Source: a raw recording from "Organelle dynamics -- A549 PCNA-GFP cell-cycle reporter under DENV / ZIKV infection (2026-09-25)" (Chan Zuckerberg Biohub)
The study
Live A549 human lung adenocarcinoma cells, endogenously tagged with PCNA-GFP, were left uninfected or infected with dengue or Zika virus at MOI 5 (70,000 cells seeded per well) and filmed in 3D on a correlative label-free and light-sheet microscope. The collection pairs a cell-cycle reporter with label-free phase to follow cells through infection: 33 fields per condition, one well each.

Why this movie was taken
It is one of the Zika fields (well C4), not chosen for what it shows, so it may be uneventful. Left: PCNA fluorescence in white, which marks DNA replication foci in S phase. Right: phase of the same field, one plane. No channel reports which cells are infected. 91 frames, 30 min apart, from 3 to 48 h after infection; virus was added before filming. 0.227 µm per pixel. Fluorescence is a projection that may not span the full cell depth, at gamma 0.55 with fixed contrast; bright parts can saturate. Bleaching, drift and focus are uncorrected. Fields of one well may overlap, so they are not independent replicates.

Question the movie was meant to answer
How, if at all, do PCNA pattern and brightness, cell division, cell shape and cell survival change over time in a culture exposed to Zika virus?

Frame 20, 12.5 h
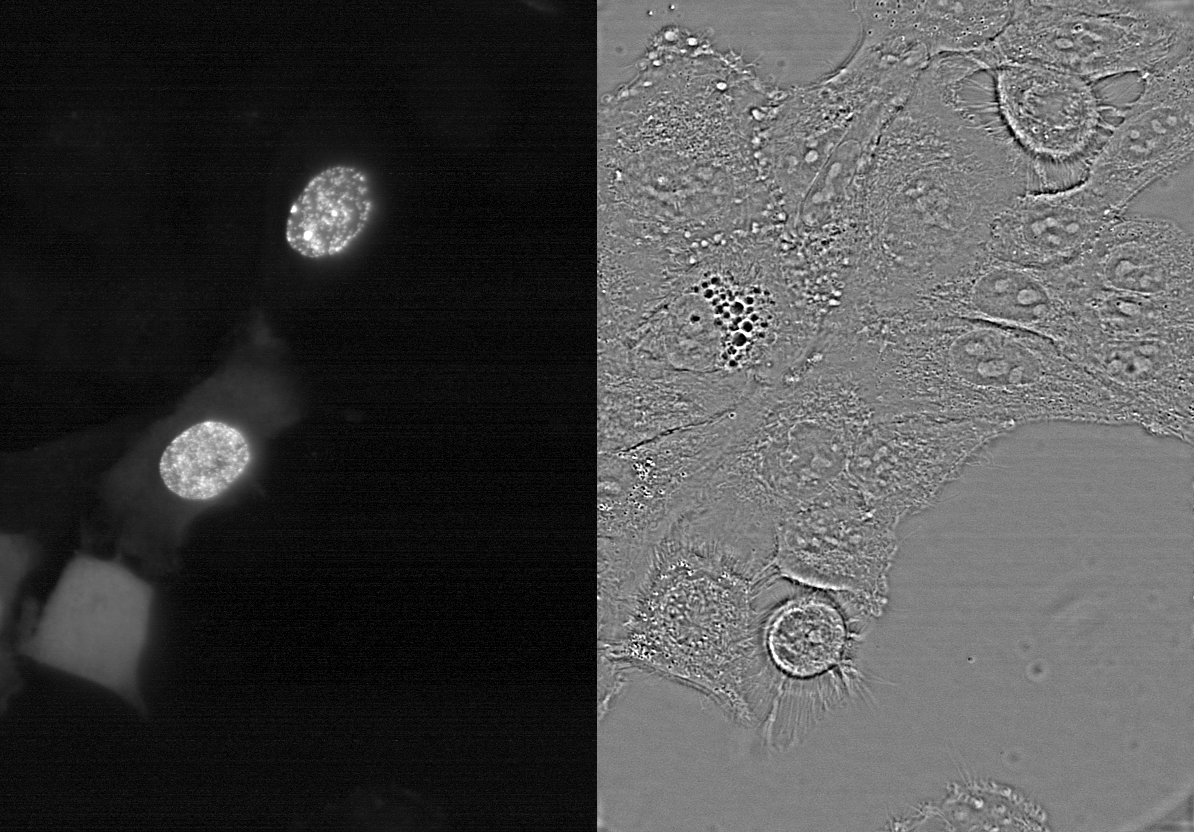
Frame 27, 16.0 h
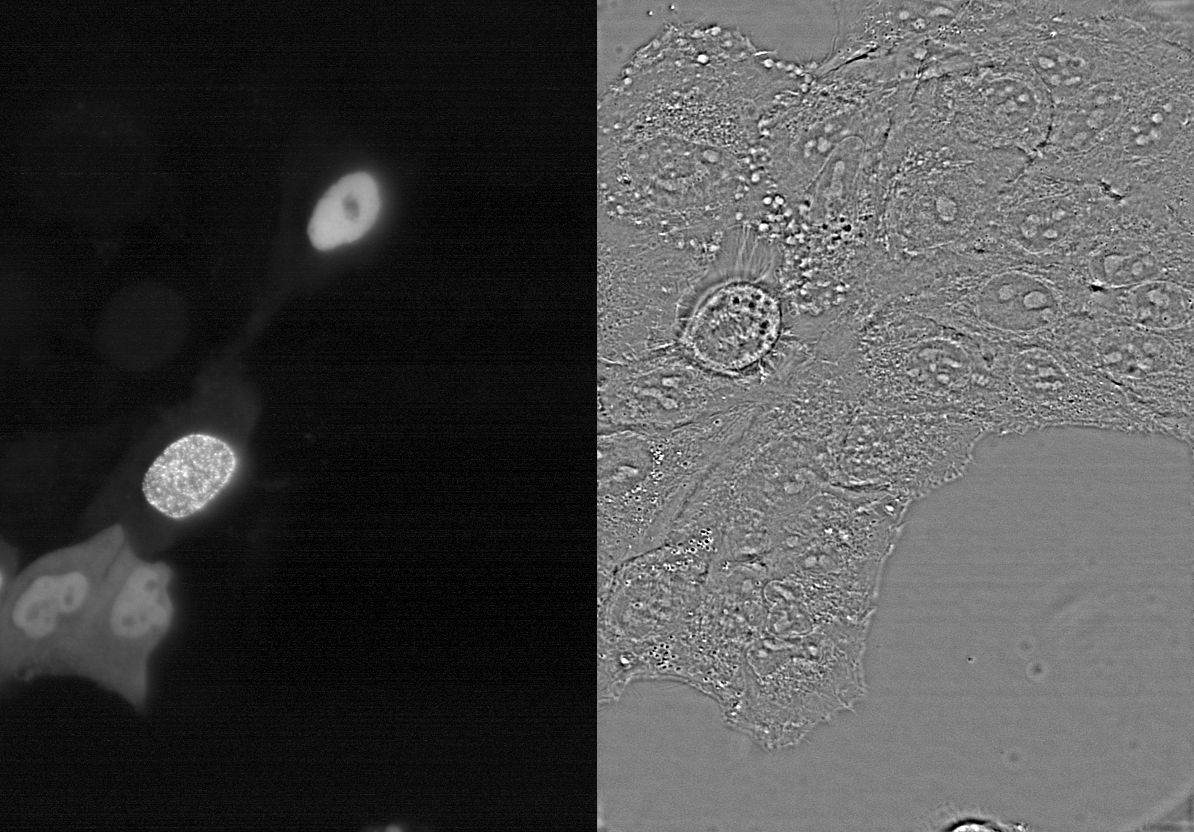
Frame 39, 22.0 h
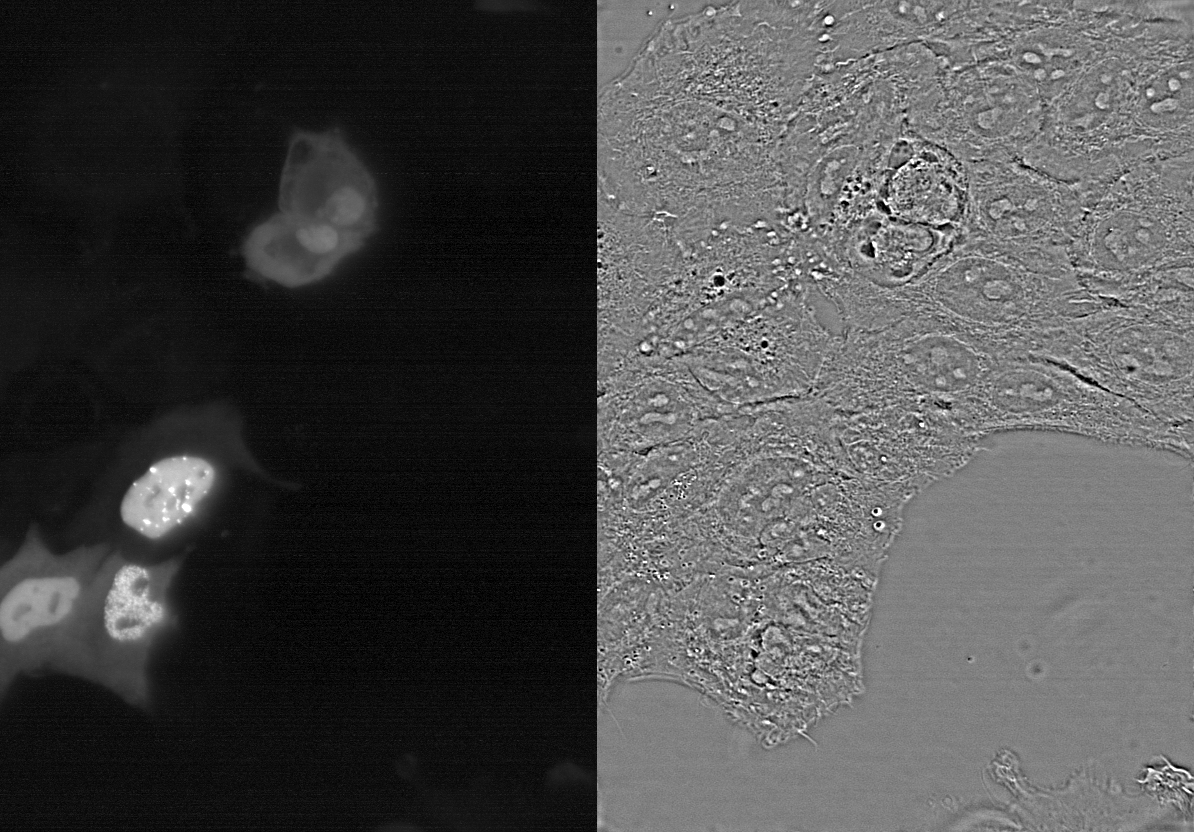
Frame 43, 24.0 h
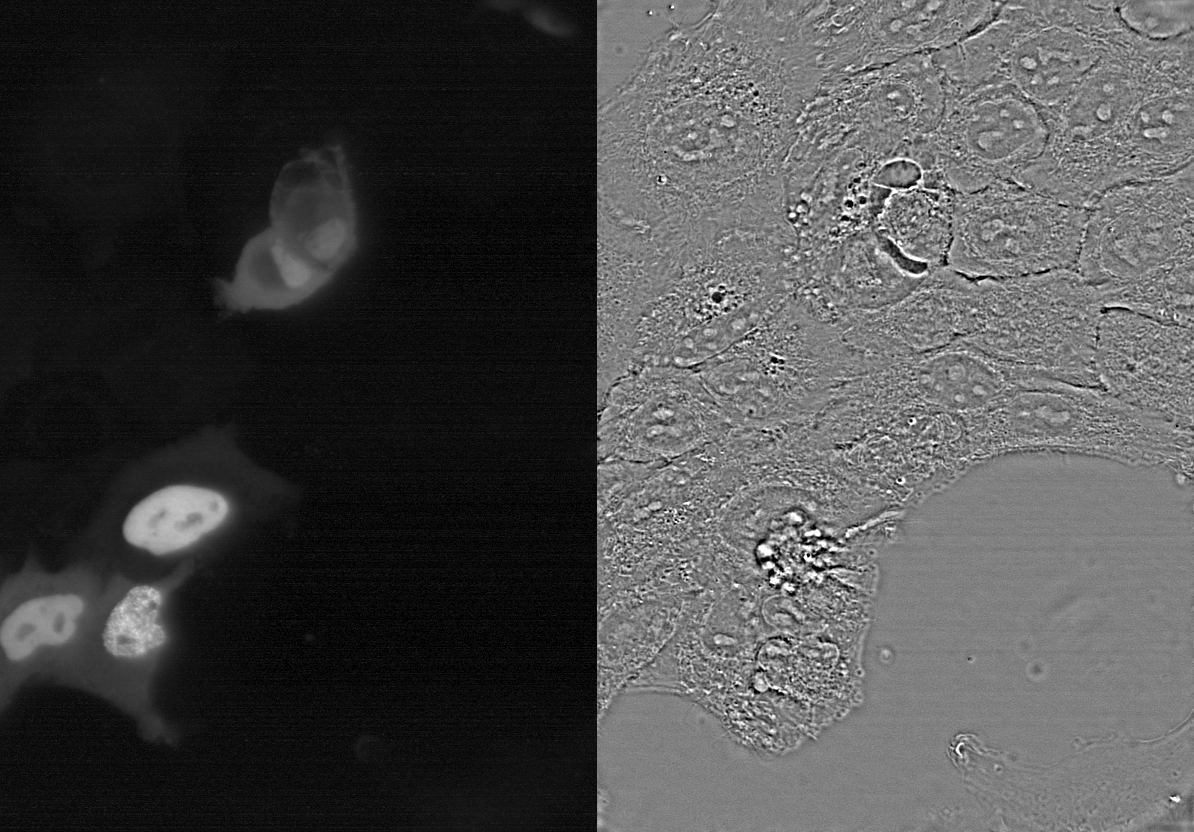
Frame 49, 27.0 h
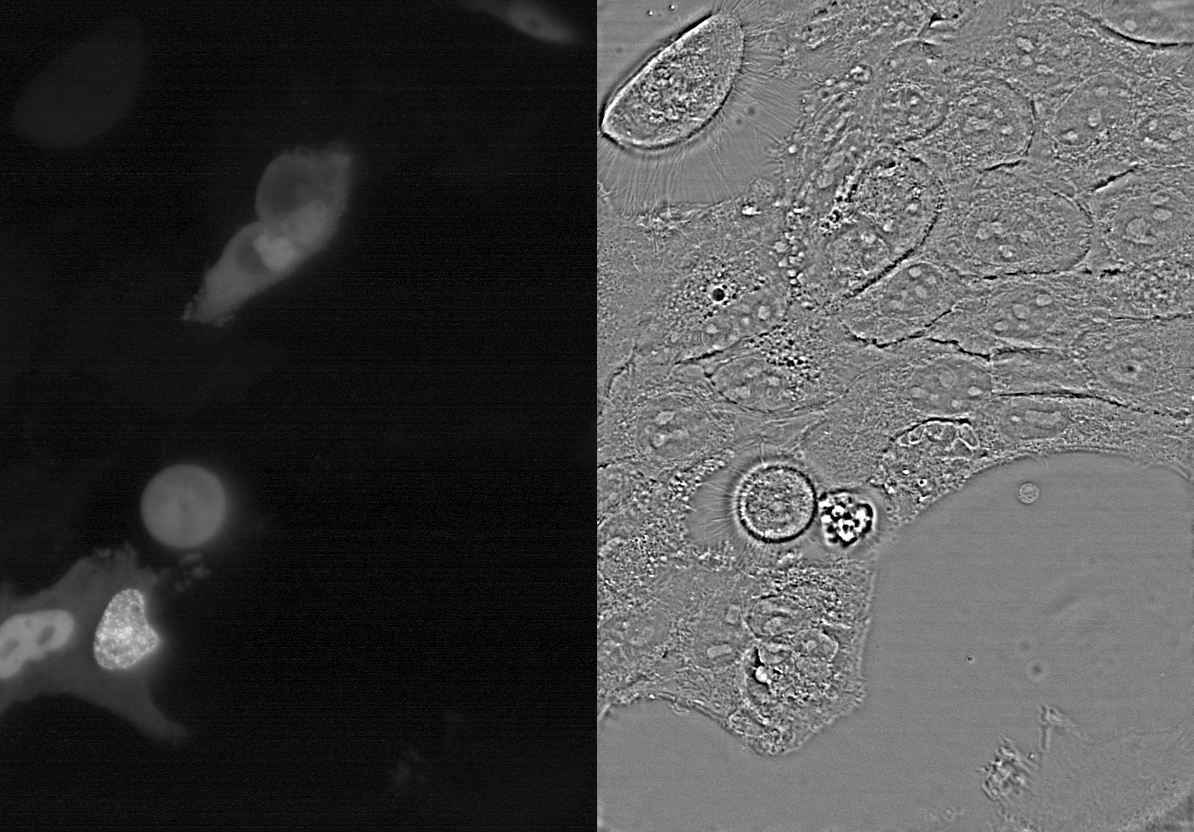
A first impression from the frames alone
G2 and mitosis lengthen in each successive tagged division, while weakly tagged neighbours still divide promptly. Seen, at 30 min sampling: from PCNA filling the cell to two bodies or nuclei took about 1 h in the edge cell (12.5 to 13.5 h), about 2 h in the uppermost cell (17 to 19 h) and about 3 h in the middle cell (25 to 28 h), which left mitosis with only one evident nucleus. Smooth-PCNA G2 also rose, from roughly 1-1.5 h to about 2 h to about 2-2.5 h. Weakly tagged cells furrowed and flattened within about 0.5-1 h as late as 28-30.5 h. Inference: a growing burden (infection, replication stress or accumulated light dose) may slow G2/M progressively in tagged cells. Three cells cannot establish a trend, and cell-to-cell variation could give the same order.

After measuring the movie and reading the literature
Two slow divisions, but no steady slowing
Two of eight glowing cells timed in Zika-exposed fields took two and three hours to divide instead of about one, but others divided quickly at the same late time, and the pause before division was not longer than in uninfected cells, so the claimed steady slowing is not there.

The missing tests come first. No channel shows infection, each condition is one well, and no chromatin or damage marker is present, so no cause can be tested here. The one cause-related test I could run, whether slow cells carry a PCNA-poor zone, came out against: one of two did.

The first reader saw three brightly tagged cells whose mitoses grew longer in order and proposed a burden slowing G2 and mitosis. The mitotic timings hold. From nuclear envelope breakdown, seen as PCNA flooding the cell within one frame, to cleavage or exit took 0.5, 2 and 3 h, and the last cell re-spread as one main body with a small blebbing fragment. Two of two weakly tagged late neighbours checked were prompt. The projection could hide a cleavage along the optical axis, but phase shows a single sphere throughout both long mitoses.

The trend does not hold. Smooth PCNA lasted about 1-1.5, 2.5 and 2.5-3 h, so the second and third cells are alike. In field C4_0301 of the same well, two of two late tagged cells broke down their envelopes at 25.5 and 27 h and had cleaved within an hour, while the middle cell was held. Across three Zika fields neither mitosis (8 cells) nor G2 (9 cells) lengthened with time (rho about 0.3, p > 0.4), though so few cells could miss a weak slope.

Uninfected fields make the G2 half less likely still. G2 there was 1.5-4.5 h in seven cells against 1-2.5 h in nine Zika cells, the opposite direction (p about 0.02). That comparison was made after looking, five controls come from one field, and it leaves out a C4_0301 nucleus that may have stayed in G2 without dividing.

What remains is two long mitoses of eight tagged in Zika fields against none of nine clearly timed in controls, which is not significant (p = 0.21). Prompt control mitoses up to 39.5 h weaken light as the reason, although light can give exactly this late-entry effect (PMC10620154). A weakly tagged C4_0199 cell stayed round for at least 9 h before blebbing; that it was in mitosis is inferred.

The nearest work is PMC5180086, where filmed Zika-infected progenitors show more abnormal mitoses. PMC9093132 reports unscheduled mitotic entry without checkpoint activation, which would suit a short G2 followed by a faulty mitosis. Left as new is at most a handful of timings in A549 cells. The archive's lineage tracks over all fields would settle it.

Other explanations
1. Growing infection burden slowing every later tagged cell: about 10%. For: order of 3 mitoses. Against: prompt divisions at 25.5 and 27 h, G2 no longer than control, no correlation.
2. Accumulated light dose producing a trend: about 5%. For: PMC10620154 shows later entry means longer mitosis under strong light. Against: control tagged mitoses at 28-39.5 h still take <=1 h. Equal exposure is inferred.
3. GFP-tag burden: about 5%. Against: strongly tagged cells in control and C4_0301 are prompt; the >=9 h round cell in C4_0199 is weakly tagged.
4. Replication stress: not testable without a damage marker. The three main cells end S with late foci before smooth PCNA.
5. Mechanical hindrance by the dead cell touching the middle cell (frames 44-53): about 10% for that cell; does not explain the uppermost.
6. Sampling or display: 30 min steps cannot turn 0.5 h into 2-3 h. The projection may hide early cleavage along the optical axis, but phase shows one sphere through frames 30-32 and 46-50. Not an excerpting effect: every frame is present.

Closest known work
Nearest: PMC5180086 (passages read). Zika-infected neural progenitors filmed with H2B-mCherry, 24-72 h: more abnormal mitoses, multipolar spindles, micronuclei, loss of progeny. Same: abnormal division outcomes in a Zika culture. Differs: progenitors and chromatin label; no lengthening with time in the passages read. Left as new here: at most two slow mitoses and a possible short G2 in A549 cells with PCNA timing.

PMC10620154 (passages read): RPE1 under high 488 nm light, later mitotic entry means longer mitosis, the exact form of the claimed trend. No virus; here late control mitoses are prompt.

PMC9093132 (passages read): Zika causes unscheduled mitotic entry with DNA damage, no G2/M checkpoint activation, mitotic catastrophe in progenitors. Would fit a short G2 and bad mitosis, not a G2 delay. Mainly fixed-cell and blot evidence in what was read.

PMC5303270 (passages read): supernumerary centriolar foci, multipolar and mispositioned spindles in Zika-infected HeLa, RPE-1, CHME-5, ReN; fixed cells.

PMC11906157 (opening seen in search only): HIV Vif pseudo-metaphase arrest.

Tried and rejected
- Trend at face value: rejected.
- G2 lengthening: rejected; control G2 is 1.5-4.5 h.
- Light dose as cause of a trend: disfavoured by late control mitoses.
- PCNA-poor zone as mark of slow cells: came out against. The uppermost cell has one (0.12-0.24 of the eroded cell area, frames 29-32), the middle, slowest cell has none (0.00, frames 45-50); 8 of 8 prompt cells with a valid mask have none (<=0.02). C2_0350 a, C2_0274 and C4_0301 B frame 47 were not valid because a neighbour or intact nucleus merged.
- Unequal daughters as a Zika mark: unusable; threshold-dependent, also in control.
- Fluorescence trace of the round C4_0199 cell: too dim; phase used. Mitosis in that cell is not shown.
- Not seen, picture limit reached: phase sheets of C2_0045 and early C2_0274, and the close-up of the middle cell's later fate.
- Against my reading that no cell is delayed in G2: one C4_0301 nucleus left S at about frame 20-21 and stayed smooth while in view without dividing, a possible long G2 arrest. It is not among the 9 G2 values, which include only cells that divided.

